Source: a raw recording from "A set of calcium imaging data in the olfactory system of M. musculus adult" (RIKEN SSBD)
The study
The authors use in vivo two-photon GCaMP imaging (Olympus FV1000) of sensory neurons, their axon terminals in glomeruli, and mitral/tufted cells, comparing activity during nasal airflow (natural breathing, artificial sniffing or continuous flow) and during odors at several dilutions.

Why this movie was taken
It is one trial of a series pairing benzaldehyde or valeraldehyde (1:100) with periodic or continuous airflow. This one is valeraldehyde with continuous airflow; odor, dilution and airflow are inferred from file labels, and the odor itself may be pulsed. The target is mitral/tufted cells, with dendrites in glomeruli inferred. GCaMP variant and genotype are not recorded. Both panels show the same 509 x 24 µm strip (0.66 µm per pixel, enlarged 3x). Top: fluorescence in gray, fixed contrast, lightly smoothed. Bottom: dF/F against the mean of 47-52 s, blurred 4 µm (black no change, red +30%, yellow +80%, white +150% or more, blue -25%, cyan -50%). 207 frames, 0.106 s apart, each the mean of 3 scans, cover 47.0-68.8 s of a 76 s recording. Stimulus times are not recorded; onset near 54 s is inferred from sampled trials of the series. No motion or bleaching correction; detector offset not subtracted.

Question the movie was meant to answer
Does fluorescence along the strip change around odor presentation under continuous airflow, and if so where, when and in which direction?

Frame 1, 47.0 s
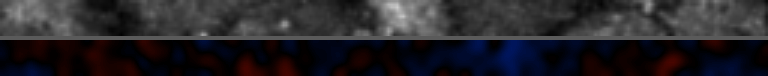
The strip crosses the surface of a mouse olfactory bulb, where each glomerulus gathers sensory axons carrying one odorant receptor type. Those axons release glutamate onto the apical tufts of mitral and tufted cells, which pass the signal to cortex, while periglomerular and granule interneurons inhibit them. GCaMP brightens as calcium enters active dendrites, so it reports depolarization and firing indirectly, and it can dim if inhibition lowers ongoing activity. The brighter patches, one near mid-strip and one toward one end, are probably dendritic tufts within glomeruli; the dark gaps may be vessels or unlabelled tissue.

In other work, many olfactory sensory neurons respond to airflow pressure as well as odorant, so breathing imposes a rhythm on the bulb. Continuous flow should weaken that rhythm, letting the experiment ask how valeraldehyde, an aldehyde that typically drives dorsal glomeruli, changes output against a steady mechanical input.

The network is now at its pre-odor baseline, about 7 s before the inferred onset. Calcium departs only weakly from the reference mean, in small patches of both signs, with a broader slight deficit just beyond the bright mid-strip patch. This could be spontaneous or airflow-driven activity, but photon noise or slight brain movement would look similar in one frame.

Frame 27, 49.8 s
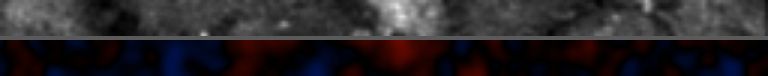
The mitral/tufted network is spontaneously active before the inferred odor onset. At 48.1-48.2 s, a dim territory about 75 µm wide, just beyond the bright mid-strip patch, rises together within two frames to about 45% above reference, and near 70% at its centre. It decays over roughly half a second and is slightly below reference by 48.8 s, while the bright patch beside it hardly changes. Across the bright patch, a territory about 40 µm wide follows with a weaker rise of 15-20% at 48.5 s.

The dim territory's width fits one glomerulus, so the dendrites there were probably depolarized together. In other work, gap junctions and shared glutamate synchronize sister mitral/tufted cells, and external tufted cells burst spontaneously. Airflow-driven sensory input could also trigger it. Neighbouring landmarks stay in place, which argues against sideways movement, though a brief focus shift remains possible.

This changes my reading of the earlier deficit here: the reference mean includes such bursts, so it probably marks quiet between them rather than inhibition. By 49.8 s only weak fluctuations remain, so later responses must outlast or exceed these transients to count as odor-driven.

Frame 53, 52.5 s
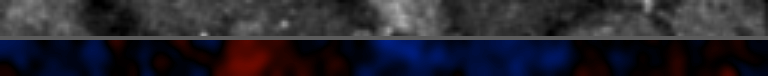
Separate glomerular territories keep flickering on their own schedules, still before the inferred odor onset. The dim territory beyond the bright mid-strip patch, which burst near 48.2 s, rises again at 51.0 s, but only to about 15%, and is below reference by 51.3 s. A second rise confined to the same territory supports reading it as one glomerulus whose dendrites are depolarized together, and its shallow deficits as quiet between bursts.

On the other side of the bright patch, a small region brightens by about 10% at 50.7 s. Its neighbour, about 40 µm wide, does the same at 51.3 s and more weakly at 52.5 s. Meanwhile the bright patch slips to 5-8% below reference.

These patches do not rise together and landmarks hold still, so a shared airflow drive or whole-field movement explains them poorly. In a trial of this series with periodic airflow, the bright patch and both ends of the strip follow every clean-air sniff, whereas the dim territory does not, which also points away from airflow. Local excitation, probably external tufted bursting or spontaneous sensory input, fits better, though the smallest changes approach noise. No sustained response has begun.

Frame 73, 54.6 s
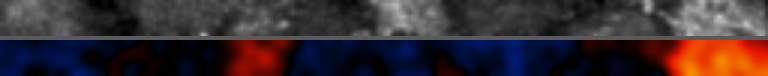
The glomerular territory at the far end of the strip has abruptly become active, probably the start of the valeraldehyde response. It stayed at baseline through 54.5 s, then climbed to roughly 45% above reference in a single frame, matching the strongest earlier burst elsewhere although this territory itself had not flickered before. The rise fills the visible territory, at least 65 µm wide and cut off by the frame edge, but falls steeply near the dark gap separating it from the neighbouring dome-shaped territory, which barely changes. Landmarks hold still, so movement is unlikely.

Sensory axons carrying a valeraldehyde-sensitive receptor are probably releasing glutamate onto this tuft, depolarizing its dendrites together and admitting calcium. The timing fits the inferred onset, though persistence must still rule out a large spontaneous burst.

The roughly 40 µm region on the other side of the bright patch had already risen to 15-20% at 54.5 s, a frame before the far end moved, and eases slightly as the far end climbs. It has flickered this strongly before, so this rise is probably spontaneous so far. The dim bursting territory stays slightly below reference, as it was beforehand, giving no clear sign of new inhibition.

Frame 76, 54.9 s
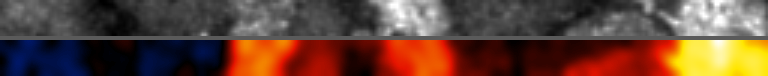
Valeraldehyde is probably recruiting several glomeruli in sequence, so the far-end rise now looks like the leading edge of a distributed response rather than one burst. Dendrites in that territory more than doubled their signal, to about 110% above reference at 54.7 s and nearly 120% a frame later, then eased to about 100%. The 40 µm region held near 15% through 54.7 s, then climbed to about 45% by 54.9 s, well beyond its earlier flickers. The bright mid-strip patch, still slightly below reference at 54.7 s, jumped to about 35% in two frames, while the dome-shaped territory rose more gradually to nearly 20%.

These staggered starts argue against a common brightness or focus change. In other work, receptors more sensitive to an odorant drive their glomeruli earlier and harder; that probably contributes here, alongside local inhibition.

The dim bursting territory rises only to about 6%, perhaps partly from scattered or out-of-focus light. The opposite end keeps its shallow deficit, so broad excitation is excluded, but odor-evoked inhibition is not established.

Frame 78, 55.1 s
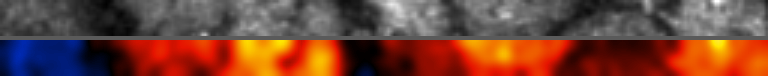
Excitation is now passing between glomerular territories: late ones switch on while the first responders subside. Dendrites in the dim bursting territory jumped together from about 6% to nearly 50% in one frame at 55.0 s, then eased slightly. Its previous faint rise therefore no longer needs scattered light as the explanation. The jump is no larger than its spontaneous burst at 48.2 s, so size alone cannot show that odor caused it. In two other valeraldehyde trials of this series, however, the same territory rises 0.3 s after the far end, which makes an odor response likely. The 40 µm region and its neighbour reached roughly 65% and 50%, and a previously quiet territory beyond them rose to about 25%.

Meanwhile the far-end territory dropped from nearly 120% to about 47%, and the bright patch fell to about 13%, with the dome also declining. Opposite changes in adjacent territories, with landmarks in place, argue against movement.

The first sensory volley is probably ending, perhaps cut short by periglomerular feedback, while later glomeruli receive slower or weaker drive. Only the outermost territory at the opposite end stays in deficit, slightly deeper, which hints at inhibition but could still be ordinary quiet.

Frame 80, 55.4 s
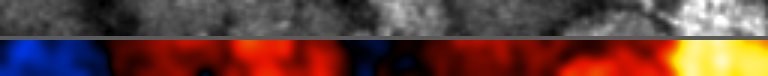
The far-end glomerular territory is firing a second volley, so its sensory drive does not come as one sustained input but in bouts. Its dendrites edged up from about 47% at 55.1 s to 55%, then surged past 100% by 55.4 s, roughly 0.65 s after the first leap. The dome-shaped neighbour rises with it, from about 11% to 23%, as in the first volley.

Meanwhile the late responders decay: the dim bursting territory falls from about 42% to 15%, the 40 µm region roughly halves, and the bright patch returns near baseline. These opposite phases rule out a common brightness change.

Pulsed odor delivery or local feedback inhibition could pace such cycles despite continuous airflow; two volleys cannot separate them. Residual breathing is a weaker explanation, because no territory showed such a rhythm before the odor. If the order repeats, the bright patch should rise next.

The opposite end has deepened during the response to about 14% below reference, beyond its pre-odor fluctuations, which strengthens the case for odor-evoked suppression without showing whether inhibition or lost input causes it.

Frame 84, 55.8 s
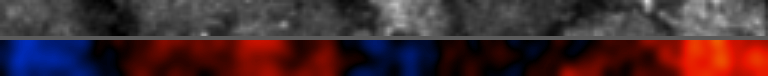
The bulb is partly repeating its activation sequence. Dendrites in the far-end glomerulus peaked near 115% at 55.5 s and fell to about 32% by 55.8 s, while the dome-shaped neighbour reached about 25% and subsided with it. As predicted, the bright mid-strip patch rose next, about 0.6 s after its first peak and one frame behind the far end, but reached only about 17% at 55.6 s and was slightly below reference by 55.8 s. Its weaker, briefer second response suggests adaptation or feedback inhibition, though variable input could do the same.

The dim bursting territory instead decays to baseline without a second jump so far. The 40 µm region holds near 15%, too little to call a new volley.

The opposite end rises almost to reference alongside the bright patch, then sinks back to about -13%. This weakens my case for sustained odor-evoked suppression there: its calcium is probably rhythmic, with troughs set by phasic inhibition or pauses in input.

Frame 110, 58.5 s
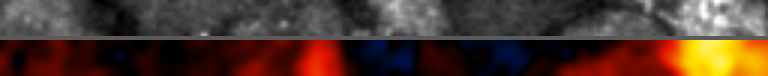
The valeraldehyde response is settling into a regular train of volleys in its most strongly driven output channel. Dendrites in the far-end glomerulus fire five more volleys, peaking at about 100-108% above reference near 56.0, 56.6, 57.2, 57.8 and 58.4 s and falling to 23-33% between them. The dome-shaped neighbour follows each one, at 14-20%, with no lag. The spacing is a steady 0.60 s, which equals the artificial sniff period used elsewhere in this series, and the rhythm was absent before the odor. Pulsed delivery of odor, perhaps with small changes in airflow, therefore explains it better than residual breathing or a locally generated cycle.

The dim bursting territory never repeats its jump, so the broad recruitment was an onset event. The bright patch and the opposite end instead carry a weak copy of the rhythm, each rising 0.1-0.15 s behind the far end. In a trial with periodic airflow these two follow clean-air sniffs before any odor, so airflow change may drive them here too. The patch's whole cycle sinks, from peaks near 7% to about reference and troughs near -15%. In other work, suppressed mitral/tufted calcium nearly always accompanies reduced glutamate input (PMC8059884), so lost tonic drive is at least as likely as lateral inhibition.

A territory about 25 µm wide beside the patch reaches 19% at 56.9 s and about 25% from 57.7 s, mostly staying there through several volleys. It is not locked to them, so local bursting is probable.

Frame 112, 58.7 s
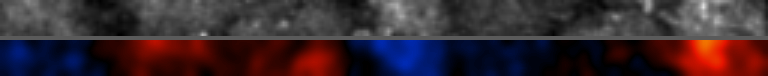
The far-end glomerulus is ending another volley, so its sensory drive still comes in bouts rather than as a plateau. Dendritic calcium there falls from about 77% above reference to 24% in 0.2 s, lasting longest in a small core that stays near 36%, while the dome-shaped neighbour returns to near reference. A fall this fast suggests that input stopped, or inhibition cut firing short, and that calcium was then cleared quickly.

The bright mid-strip patch stays just below reference at first, then drops in one frame to about -12%. The opposite end falls with it, from about 6% to -6%. These distant territories have risen and fallen together in every cycle so far, about one frame behind the far end, which suggests shared timing from airflow or widespread inhibition. A brief focus shift could contribute, but a territory between them rises to about 10% as they fall, which argues against uniform dimming.

The small territory beside the bright patch eases from about 26% to 14%, decaying more slowly than the far end, as expected for a separately timed burst.

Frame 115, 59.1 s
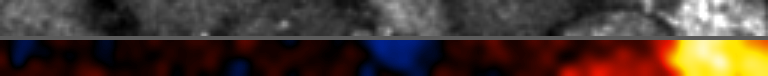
The far-end glomerulus fires another volley, peaking 0.6 s after its last, so its sensory drive keeps its fixed rhythm. Its dendrites climb from a trough of about 24% to 40% by 58.9 s, jump to about 94% in the next frame, then level off near 98%. Against the first peak of nearly 120%, more than 4 s earlier, this is a decline of less than a fifth, so adaptation is mild; troughs have also become slightly deeper. A brief pause in input or phasic inhibition must separate the volleys. The dome-shaped neighbour follows to about 16%, again in step but weaker.

The bright mid-strip patch begins to recover, from about -13% to -7%, while the opposite end climbs from about -10% to reference. Both trail the far-end leap, as in earlier cycles, so the patch has not dropped out of the rhythm; it rides on a lowered level. Reduced tonic input or lasting inhibition could set that level.

The small territory beside the patch fades to near baseline with no new burst, so its activity is not locked to each far-end volley.

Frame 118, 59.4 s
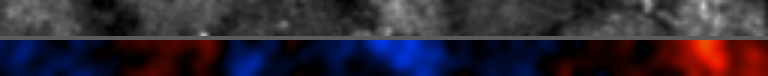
The far-end glomerulus is ending this volley as it ended the last, so each bout of sensory drive probably stops abruptly and leaves calcium to clear. Its dendrites fall from about 98% above reference at 59.1 s to 21% by 59.4 s, with the same small core lasting longest. That core may hold more strongly driven dendrites. The dome-shaped neighbour again fades toward reference.

The opposite end rises to about 12% at 59.2 s while the bright mid-strip patch recovers almost to reference. Both then sink, to about -6% and -14%, as the far end clears. Their joint peak again comes about 0.1 s behind the far-end peak and 0.6 s after their previous one, so both carry a weak, delayed version of the same rhythm, with the patch riding on a lowered level.

Shallow deficits also appear between them, so widespread inhibition, an airflow-linked pause in input, or slight focus change could contribute. One intervening territory stays slightly above reference, which argues against uniform dimming.

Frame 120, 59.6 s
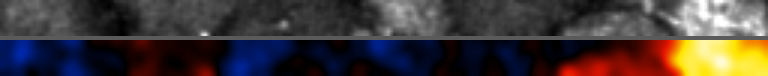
The far-end glomerulus is firing another volley, still 0.60 s after the last, so its rhythmic drive persists at an unchanged pace about 5 s into the response. Its dendrites leap from about 21% to 62% above reference in one frame and reach about 99% in the next. This matches the peaks of the previous few volleys, though it remains somewhat below the first, so after mild early adaptation the output is holding steady. The dome-shaped neighbour rises in the same step to about 13%, which supports shared timing.

The bright mid-strip patch recovers from about -14% to -5% as the far end rises. Fast lateral inhibition from that glomerulus should push it down instead, so such inhibition would need a delay; weak shared input fits more simply. The opposite end is still near -10% and has not yet begun its rise. In earlier cycles it followed the far end by about 0.1-0.15 s, so it probably lags again.

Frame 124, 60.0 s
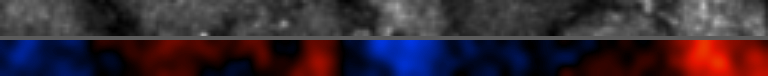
The bulb is completing another rhythmic cycle, with distant glomeruli taking part at different phases. Dendrites at the opposite end jump from about -8% to 9% at 59.7 s and 14% at 59.8 s, then fall back below reference by 60.0 s. This repeats the lag of 0.1-0.15 s seen in each cycle: both probably receive the same pulsed drive, arriving later or more weakly at the opposite end.

The far-end glomerulus eases to about 91% at 59.7 s, drops to 33% by 59.9 s, then slows near 24% as remaining calcium clears. The dome-shaped neighbour fades with it.

The bright mid-strip patch rises almost to reference at 59.8 s, then sinks to about -16% by 60.0 s, in step with the opposite end. It peaks just after the far end and sinks as the far end clears, so delayed lateral inhibition remains possible, but paused input would produce the same pattern. Just beside the patch, a small territory rises to about 15% as the patch falls, probably a local burst; opposite changes with landmarks in place argue against a focus shift.

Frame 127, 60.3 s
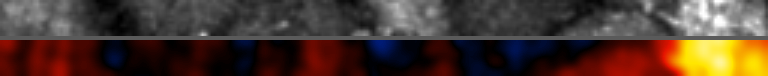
The far-end glomerulus fires its tenth volley, again 0.6 s after the last, so pulsed drive still dominates nearly 6 s into the response. Its dendrites leap from about 24% to 82% above reference by 60.1 s, peak near 107% in the next frame, then begin to ease. That is as strong as the volleys four seconds earlier. The dome-shaped neighbour joins at once, to about 15%.

The opposite end stays in its trough until 60.1 s, then climbs to about 11% by 60.3 s. A lag repeated in every cycle is not coincidence; slower or weaker sensory input carrying the same rhythm is probable. The bright mid-strip patch rises with it, from about -16% to reference, while the far end is still high. That supports shared input over fast lateral inhibition, though delayed inhibition could still produce the next trough.

The small territory beside the patch holds near 10%, so its activity is weak and drawn out rather than a single brief burst. The dim bursting territory stays near reference, arguing against a uniform focus change.

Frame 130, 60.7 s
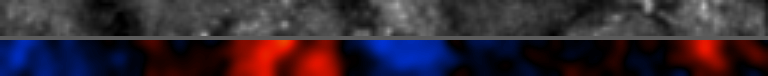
The far-end glomerulus is shutting off more completely than between earlier volleys. Its dendrites fall from about 84% above reference at 60.3 s to 27% by 60.5 s, then to about 10% across the territory by 60.7 s, with only the usual core near 20%. Recent troughs stopped at 21-28%, so this one is already deeper. In other trials of this series the train also lasts about 6 s, and in one trial where it starts over a second later it ends correspondingly later. The odor pulses have therefore probably ended here, although a single missed pulse would look the same so far.

The opposite end and bright mid-strip patch sink together, to about -9% and -15% by 60.7 s, supporting their shared rhythm. As they fall, the small territory beside the patch jumps to about 22%, and its 40 µm neighbour follows one frame later to the same level. Neither territory has been tied to a fixed phase of the cycle, so a local burst spreading or shared between neighbours is more likely than a late sensory volley, and release from inhibition is also possible. Stable landmarks argue against a focus shift.

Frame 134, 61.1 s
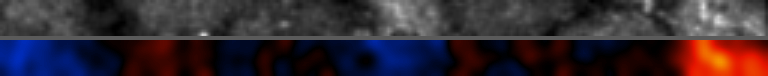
The far-end glomerulus falls silent, then begins a slower activation of a different kind from its volleys. Its dendrites clear completely to reference by 60.8-60.9 s, when the next volley was due, so the pulsed drive has stopped after ten volleys. The core then leads a gradual rise to about 14% across the territory at 61.0 s and 33% at 61.1 s, with the core near 45%. Earlier volleys reached 80% or more within two or three frames, and each recruited the dome-shaped neighbour, which now stays at reference. Weaker, less synchronous drive is likely, perhaps from odorant remaining after the pulses; the peak may still be coming.

The two territories beside the bright patch decay together from about 20% to reference by 61.1 s, fitting a single brief burst followed by calcium clearance. The patch reaches about -19% at 60.8 s while the far end is silent, then begins recovering to about -9%. Its deepest trough therefore comes without a far-end volley, which makes inhibition driven by those volleys a poorer explanation and favours paused or reduced input. The opposite end remains near -10%.

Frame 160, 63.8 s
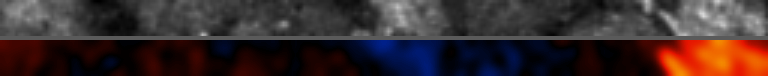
The far-end glomerulus has switched from pulsed to sustained output. Its dendrites rise to about 77% above reference by 61.6 s, and above 90% in the core, then decline smoothly to about 42% by 63.8 s without the 0.6 s rhythm. Volleys fell further than that within 0.3 s, so calcium clearance alone cannot set this pace and firing probably continues and tapers. A repeat valeraldehyde trial shows the same sustained phase, while two benzaldehyde trials do not, and under periodic airflow valeraldehyde instead gives pulses here that follow each sniff. Lingering valeraldehyde carried by the ongoing airflow is therefore the most likely drive.

A thin process reaching toward the dome also brightened during the volleys, but it now climbs later than the core and holds near 30% as the core fades, so it is probably a separate, more slowly driven dendrite. A slight focus change could exaggerate it. The dome itself stays near reference.

The bright patch dips to about -16% near the far-end peak, then recovers to about -8%, while the opposite end returns to reference or slightly above; any inhibition is selective. The dim bursting territory fires briefly at 61.2 s, to about 15%. Across the patch, the 40 µm territory reaches about 20-27% at 63.1-63.4 s and is quiet by 63.7 s, probably a local burst.

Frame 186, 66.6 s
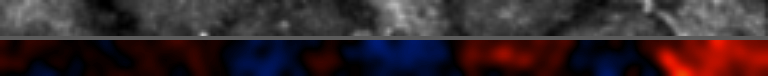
The network is returning toward its pre-odor state while its strongest channel tapers. Dendritic calcium in the far-end glomerulus falls from about 42% to 20% above reference over 2.8 s, with no renewed volley, so weak sustained input or firing probably continues beyond simple calcium clearance. The thin process toward the dome fades in proportion, supporting its assignment to the same tuft over a focus change.

The dim bursting territory is bursting again: it reaches about 15% at 64.0 and 64.6 s and 18% at 65.5 s, each time falling below reference within half a second, and is starting a weaker rise at 66.6 s. These bursts resemble its pre-odor ones but come more often, which could reflect renewed excitability after the odor or chance. On the other side of the bright patch, the 40 µm territory active at 63.4 s reaches about 17% at 64.8 s and is quiet by 65.2 s.

The bright patch fluctuates between about -3% and -12%, less deeply than just after the pulses but still below its pre-odor level. That weakens inhibition scaled to far-end activity; longer-lasting inhibition or lost tonic input fits better. Local bleaching could contribute.

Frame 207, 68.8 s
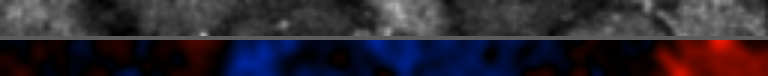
The network has mostly returned to its pre-odor pattern, but its strongest channel has not fully recovered. The far-end glomerulus slips from about 20% above reference to 17% by 67.3 s and ends near 15%. Weak ongoing firing, perhaps from lingering odorant, could hold calcium there; a repeat trial keeps a similar residue in the same place. The thin process also stays about 15% up, so a small lasting focus shift could contribute.

Elsewhere, only brief or weak local activity remains. The dim bursting territory finishes a burst of about 9% at 66.7 s and is below reference again within about 0.3 s, as after its pre-odor bursts. The opposite end stays within a few percent of reference and no longer pulses.

The bright patch regains reference at 66.9 s, then sinks to about -12% by 68.4 s. That recovery makes bleaching an unlikely cause of its deficit; fluctuating inhibition or lost tonic input fits better.

The main response was therefore local, pulsed excitation, with weaker suppression elsewhere whose mechanism is unproven.

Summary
In the olfactory bulb, sensory axons carrying one receptor type excite the mitral/tufted dendrites of one glomerulus, while local interneurons inhibit them; GCaMP reports the resulting calcium. Before 54 s, separate territories flickered independently, including bursts of about 45% at 48.2 s and 15% at 51.0 s in the dim territory beside the bright mid-strip patch. From 54.6 s the far-end territory more than doubled its signal, and others joined in a staggered sequence over about half a second, the dim territory reaching nearly 50% at 55.0 s. That broad recruitment did not repeat. The far end instead fired ten volleys from 54.8 to 60.2 s, spaced 0.60 s throughout, with peaks easing only from about 119% to 98-107%. It fell silent near 60.9 s, rose again more slowly to about 77% by 61.6 s without pulses, then declined smoothly to about 15% by 68.8 s. The bright patch and the opposite end carried weak, delayed copies of the rhythm; the patch's level sank to troughs of -13 to -19%. Brief local bursts continued elsewhere.

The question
Yes for excitation. Fluorescence changes clearly around the inferred onset. The far-end territory rises most and longest (from 54.6 s, still elevated at 68.8 s), first in pulses and then smoothly. At 55.0-55.1 s several other territories are also excited, but afterwards strong activity is confined to the far end, with its dome-shaped neighbour following at 14-25% until 60.2 s. Decreases occur at the opposite end, to about -14% in the troughs of each cycle until 61.1 s, and in the bright patch, which stays mostly below reference after 56.8 s. A repeat valeraldehyde trial shows the same excitation, rhythm and decreases. The patch's decrease also appears with benzaldehyde, so it is not specific to valeraldehyde. The decreases are reproducible, but this signal cannot tell inhibition from lost input. Odor onset and offset remain inferred, and there is no air-only trial among those compared.

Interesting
1. Far-end volleys keep a 0.60 s period (SD about 0.02 s) despite continuous airflow. That equals the artificial sniff period of this series. The rhythm is absent before the odor and after about 60.6 s, and in a trial whose response starts about 1.2 s later it also ends about 1.2 s later. Pulsed delivery of odor or airflow is therefore much more likely than breathing or a local oscillator. Recording odor concentration and nasal pressure would settle it.

2. After the pulses, the far end shows a second, sustained response that recurs in the repeat valeraldehyde trial, at about half the size, but not with benzaldehyde under continuous airflow. With periodic airflow, valeraldehyde gives sniff-locked pulses there instead. Lingering valeraldehyde carried by the airflow is probable. Measuring odor clearance, and imaging the sensory axons, would test this against an offset response.

3. The opposite end and the bright patch trail the far end by 0.12-0.14 s in this trial. Both follow clean-air sniffs in a periodic-airflow trial before odor, so they may report airflow changes rather than valeraldehyde. The patch's lowered level could mean lost tonic airflow drive or slow inhibition; in other work, suppressed mitral/tufted calcium nearly always accompanied reduced glutamate input (PMC8059884). Confidence is moderate for the lag and low for the cause. Glutamate imaging in the same glomerulus, local GABA receptor block and odor-free pulses would separate these.

